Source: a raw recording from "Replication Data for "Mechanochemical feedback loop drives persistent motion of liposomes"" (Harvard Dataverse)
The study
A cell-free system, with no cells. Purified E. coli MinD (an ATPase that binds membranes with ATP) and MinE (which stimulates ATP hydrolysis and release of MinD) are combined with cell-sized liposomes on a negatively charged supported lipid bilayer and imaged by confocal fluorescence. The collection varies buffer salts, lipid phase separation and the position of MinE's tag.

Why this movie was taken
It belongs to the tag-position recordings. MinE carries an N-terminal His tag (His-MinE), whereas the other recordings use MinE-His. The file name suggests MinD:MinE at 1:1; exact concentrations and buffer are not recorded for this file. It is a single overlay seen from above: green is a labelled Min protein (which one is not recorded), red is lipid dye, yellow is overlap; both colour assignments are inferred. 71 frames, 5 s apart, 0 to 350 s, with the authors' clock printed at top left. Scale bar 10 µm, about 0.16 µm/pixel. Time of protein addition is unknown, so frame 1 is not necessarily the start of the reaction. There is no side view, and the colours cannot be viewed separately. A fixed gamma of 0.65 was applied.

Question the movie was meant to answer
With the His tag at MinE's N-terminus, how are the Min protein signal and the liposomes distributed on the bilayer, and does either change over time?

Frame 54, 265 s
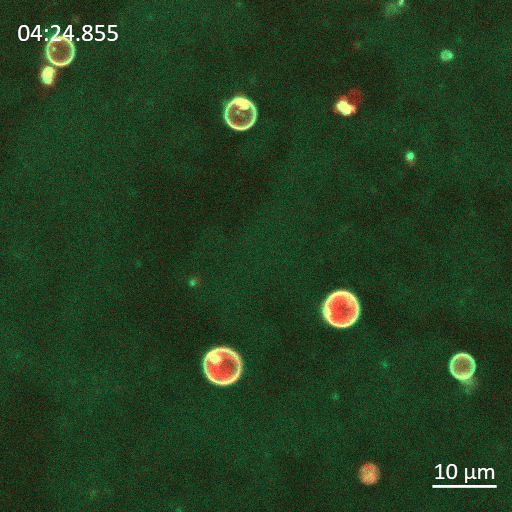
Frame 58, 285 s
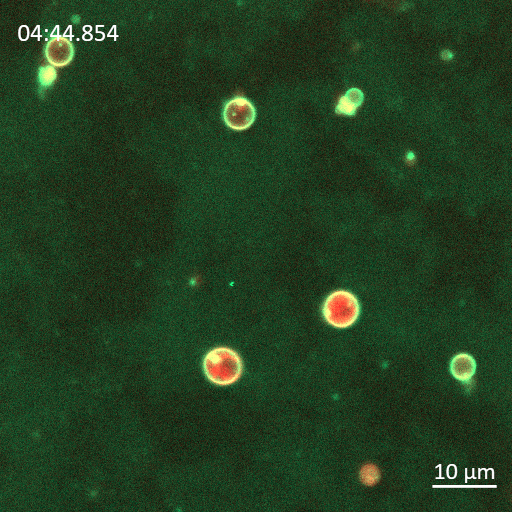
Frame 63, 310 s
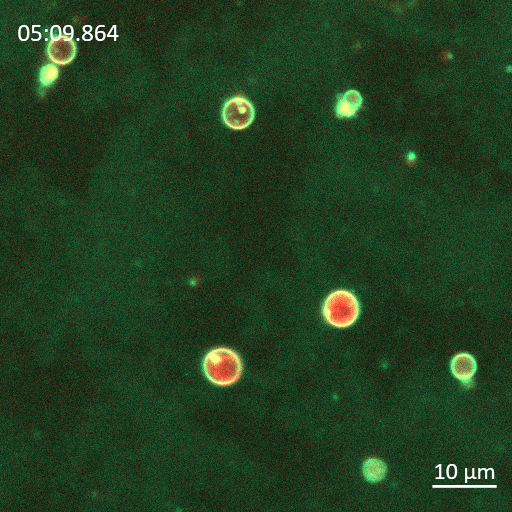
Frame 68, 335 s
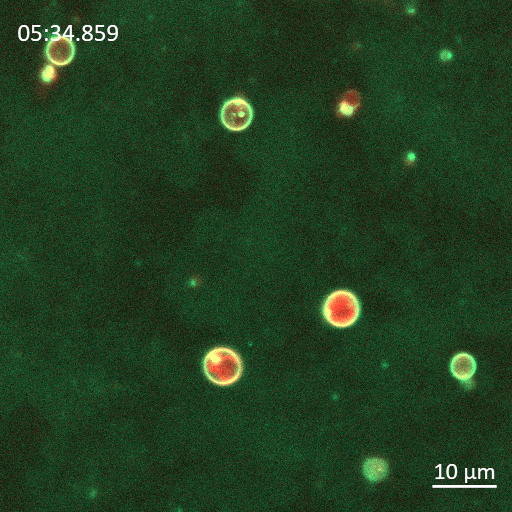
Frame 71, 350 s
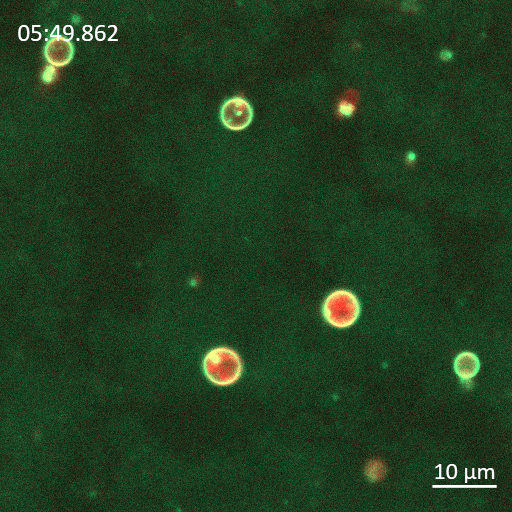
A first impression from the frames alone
A Min-poor liposome abruptly becomes Min-binding, then releases its Min about 35-40 s later. In the frames, this compact, lipid-rich liposome stays Min-poor through about five bilayer cycles. Within one 5 s interval (305-310 s) its Min signal rises about 2.5-fold over the whole disc, its outline widens from about 3.6 to 4.2 µm, it shifts about 1 µm, and its lipid signal falls by more than a third. The Min signal then fades from 340 s and is about a quarter of its 310 s level by 350 s, while the lipid signal stays low and does not fall further. Simple recruitment would not lower the lipid signal. Inference: a stacked or multivesicular liposome opened or shed a layer and exposed membrane that MinD can bind and MinE can clear. It could have failed by osmosis or heating, or Min bound outside could have stressed it. If real, membrane architecture can gate entry into the Min cycle. This is a single event.

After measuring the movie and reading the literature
Stuck liposome jumps, then gains and loses Min
One small immobile liposome that held a low Min signal for five minutes jumped about 1 µm between two frames, dimmed and blurred in the lipid colour, and took on a bright Min coat that faded within about 40 s; why it did so was not tested.

What is missing comes first: there is no z-stack, leakage dye or Min-free control, so the cause is untested, and this is one event on 1 of 4 immobile liposomes measured.

The event itself is real. A liposome about 3 µm wide near the lower edge stayed almost still for 305 s. Within one 5 s interval it moved 0.95 µm, its Min signal rose 2.6-fold and its lipid signal fell 36%. The rest of the field did not shift, and three other immobile liposomes showed no comparable step. Min fell to 25% of its 310 s level by the last frame; lipid did not recover.

Two parts of the first reading change. The liposome was not empty of Min beforehand: its core was several times brighter in green than the bilayer, and lipid without Min shows this is not bleed-through. And a Min coat can come and go here without any opening: an upper-right sphere gained a coat at 285 s and lost it by 335 s at almost constant lipid signal. That is one liposome, not a rule. The two mid-field liposomes kept steady coats, varying by under 2%.

The lipid change is ambiguous. The later lipid image fits a blurred and dimmed copy of the earlier one better than a dimmed copy alone, which favours movement out of focus; but 39% dimming remains after blur. In a single-plane overlay, a change of height could produce dimming, blur and a wider outline with no lipid lost. No lipid appeared around the site. In a z-stack movie of the dataset a liposome base is lipid-bright and MinD-dark inside a MinD rim, but the target showed a clear rim only at 305 s. I put rolling, lifting or partial detachment at about 0.4, opening or shedding at 0.3 and replacement by another liposome at 0.2.

Timing does not show that Min caused it. The event fell at the sixth local bilayer crest, and the five before did nothing.

The event was not found in three other movies measured. The search recovered planted events in 6 of 6 trials, but followed one liposome per frame at about 100 s spacing. The source paper could not be read. The nearest paper opened, PMC6823393, reports Min waves displacing an attached vesicle; PMC7986748 reports adhesion-dependent deformation by Min cycles. What is left as new is one unexplained coincidence of jump, lipid dimming and Min gain.

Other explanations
1. Opening or shedding of a layer in a stacked or multivesicular liposome (first reader), about 0.3. For: blur does not by itself remove 39% of the lipid signal, which stays low; green outline wider than red. Against: red also blurred; no lipid around the site, though lipid lost upward would be missed; no leakage marker.
2. A second, Min-coated liposome replaced or pushed aside the first, about 0.2. For: 1 µm jump, new size, different Min behaviour, loose liposomes in the field. Against: covering would add lipid, and red fell; the newcomer would have to settle within 5 s and have a similar red core.
3. Ordinary Min recruitment alone, about 0.05. Gives the green change but not the jump or lipid loss, and five earlier crests did nothing.
4. Stage jump, refocus, splice or display change, below 0.03: the rest of the field did not change.
5. Dye quenching or masking by Min, about 0.02: red does not recover as green falls, and the upper-right sphere keeps its red under a Min coat.

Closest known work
PMC6823393, opened in passages, is the nearest. Same: liposomes switch Min between membrane and lumen periodically, and Min waves can displace or expel an adjacent vesicle attached to a waving liposome. Differs: Min is made inside; no stuck lipid-dense liposome that gains Min as it loses lipid signal was seen in those passages.
PMC7986748, opened in passages. Same: Min over a supported bilayer, reversible membrane deformation in step with oscillations, adhesion changing the outcome. Differs: flat vesicle sheets and tubes; it says earlier GUVs on bilayers gave no indication of mechanical effects.
PMC4197780, not opened, opening lines only: osmotic swell-burst cycles of giant vesicles, without Min; relevant to the rupture rival.
Left as new: one coincidence of a jump, lipid dimming and Min gain on a single liposome, cause unknown.

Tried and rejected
Splice, duplicate frame and lateral stage shift: rejected. Lipid bleed-through as source of early green: rejected. Local lipid deposit: not seen. Dimming without blur: poorer fit. My first measurements of the two mid-field liposomes used wrong centres and are withdrawn; a check re-measured them at the right place, and the result went against my earlier statement that stuck-then-freed membrane simply joins a cycle all open membrane follows. Box sums for the upper-right and top-left objects contain saturated pixels, so only the unclipped upper-right sphere was used. Raw-data limits: this is a rendered single-plane overlay, so a height change can produce lipid dimming, blur and a new outline without any loss of lipid; averaging is not involved, and the excerpt ends mid-decay. Literature searches for multilamellar opening and external Min on giant vesicles gave no direct match.

